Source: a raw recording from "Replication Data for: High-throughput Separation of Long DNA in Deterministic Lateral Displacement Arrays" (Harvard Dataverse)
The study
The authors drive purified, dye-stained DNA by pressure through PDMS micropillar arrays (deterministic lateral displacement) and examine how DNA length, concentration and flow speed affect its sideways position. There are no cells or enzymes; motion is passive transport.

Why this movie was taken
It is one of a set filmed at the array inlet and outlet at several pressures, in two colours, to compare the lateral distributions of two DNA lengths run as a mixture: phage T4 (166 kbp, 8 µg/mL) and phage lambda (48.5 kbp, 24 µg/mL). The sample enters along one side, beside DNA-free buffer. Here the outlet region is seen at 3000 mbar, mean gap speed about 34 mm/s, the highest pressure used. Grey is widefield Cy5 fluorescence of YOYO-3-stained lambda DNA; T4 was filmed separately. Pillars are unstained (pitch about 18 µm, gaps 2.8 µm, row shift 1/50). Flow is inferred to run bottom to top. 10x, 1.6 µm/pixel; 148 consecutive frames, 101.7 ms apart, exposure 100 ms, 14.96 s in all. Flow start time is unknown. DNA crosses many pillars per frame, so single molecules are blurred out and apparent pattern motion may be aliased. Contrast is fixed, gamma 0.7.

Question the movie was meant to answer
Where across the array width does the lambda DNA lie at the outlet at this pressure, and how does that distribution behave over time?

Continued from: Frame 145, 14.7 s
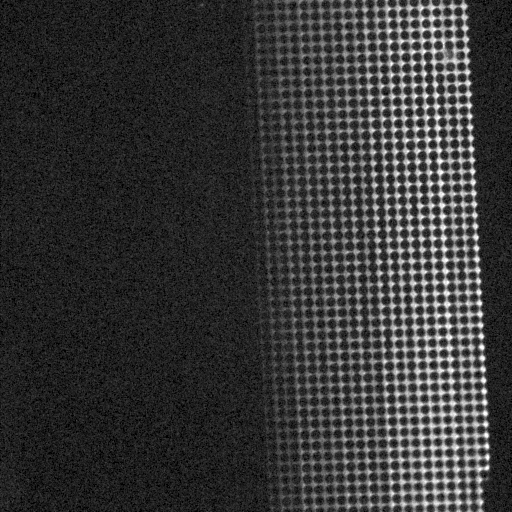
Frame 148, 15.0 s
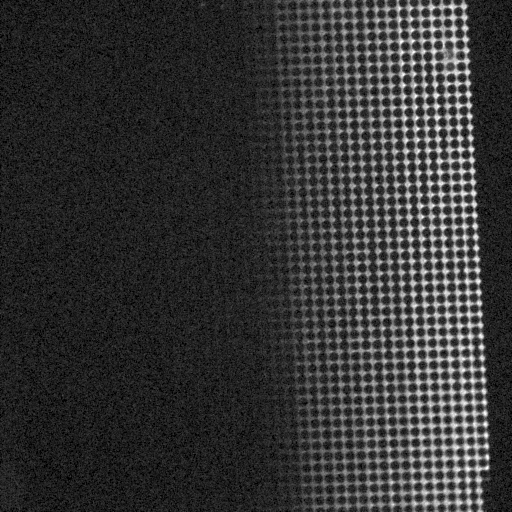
The lambda band ends by drawing inward, then loses its structure again. By 14.8 s the DNA falls off at a lane about 17 columns from the side wall, leaving only a weak fringe to about 20, and the nine-column core has lost contrast. Narrowing after the upstream fringe had begun to dim is what a distribution carried in from upstream would give. At 14.9 s a weaker lane keeps the boundary in the same column, and DNA is richest in the six or seven wall-side columns. By 15.0 s the lane is gone and DNA declines smoothly outward, though the main limit stays near 17.

A second thin lane at 14.9 s lies near 20 columns, and a far one about 24, probably another aggregate, again within the range of earlier exits. Lambda thus remains wall-enriched to the last exposure, around an average profile that has hardly moved in 15 s: the final third matches the first to within a few percent across most of the band. What never settles is the load in single columns. That load varies almost independently from column to column and is largely forgotten after two exposures, as expected of uneven DNA carried down separate lanes; unstable flow may add to it.

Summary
Pressure drives stained lambda DNA through the pillar lattice at about 34 mm/s in the gaps, and the signal reports local DNA concentration, because fluid crosses the field in roughly 70 ms, less than one exposure. The average lambda profile is steady: the first and last thirds of the movie match within a few percent across most of the band, and the centre of the distribution stays within a fraction of a column. Lambda is enriched toward one side wall from 0.0 to 15.0 s. On this profile, single columns gain and lose DNA from one 0.1 s exposure to the next. The core total varies by only about 3%, the outer flank by about 15%. These changes are nearly independent from column to column and largely forgotten after two exposures. Flank-poor (4.0, 7.0 s), flank-rich (2.4, 13.5 s) and sharp-edged (10.9-11.2 s) moments are excursions, not a cycle. Changes at the upstream end reappear downstream one exposure later, so DNA arrives already unevenly distributed. Lambda filmed at 1000 mbar fluctuates comparably but more slowly, so much of this is probably uneven DNA carried along; unstable flow of stretched DNA may contribute. Thin lanes occasionally ran far outside the band.

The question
The movie answers this well for position and short-term behaviour. Lambda lies against one side wall: about 60% of its signal is in the nearest eight columns (about 140 µm), and it falls to half the wall-side level near 13 columns (about 230 µm). Its outer limit fluctuates between roughly 15 and 22 columns (260-390 µm) of an array about 30 columns wide, without drift or widening. Compare 7.0, 9.8, 11.6 and 15.0 s. The movie cannot show whether lambda was displaced, because this needs the inlet profile. T4, filmed separately at the same pressure, is richest 15-20 columns out, so its main stream lies beyond the lambda core but overlaps the lambda flank. Flow start is unknown, so drift slower than 15 s is untested.

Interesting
1. Rare, thin lanes run 24-28 columns from the wall, and seven times in the same column, 25 out (0.0, 2.7, 3.1, 7.9, 9.8, 10.4, 13.0 s). Lambda at 1000 mbar shows lanes in that column too. They could be entangled DNA or aggregates bumped at every row; T4 crosstalk could contribute. The recurrence is certain, the identity only a guess. Millisecond two-colour imaging, and lambda-only runs with and without filtering, would test this.

2. Core and flank do not trade DNA: their totals are uncorrelated, and between 7.0 and 7.2 s the flank gained a third while the core stayed level. Large elastic waves have been reported at 400 µg/mL, about four times the lambda overlap concentration [PMC10893274], against 32 µg/mL of total DNA here. For equal fluid volumes, the flank still fluctuates somewhat more at 3000 than at 1000 mbar, so a weak instability is not excluded. Tracer beads in the DNA-free buffer, inlet filming and varied DNA concentration would separate this from uneven supply.

3. Some narrow streams outlast the DNA passing through them: 17 columns out at 2.1-2.5 and again at 10.9-11.2 s, and 21 columns out at 8.5-8.8 s. DNA may be focused transiently at concentration borders. Persistence is fairly secure, the mechanism is not. Fast imaging with a small dye marking the sample stream would show whether lanes follow its border.

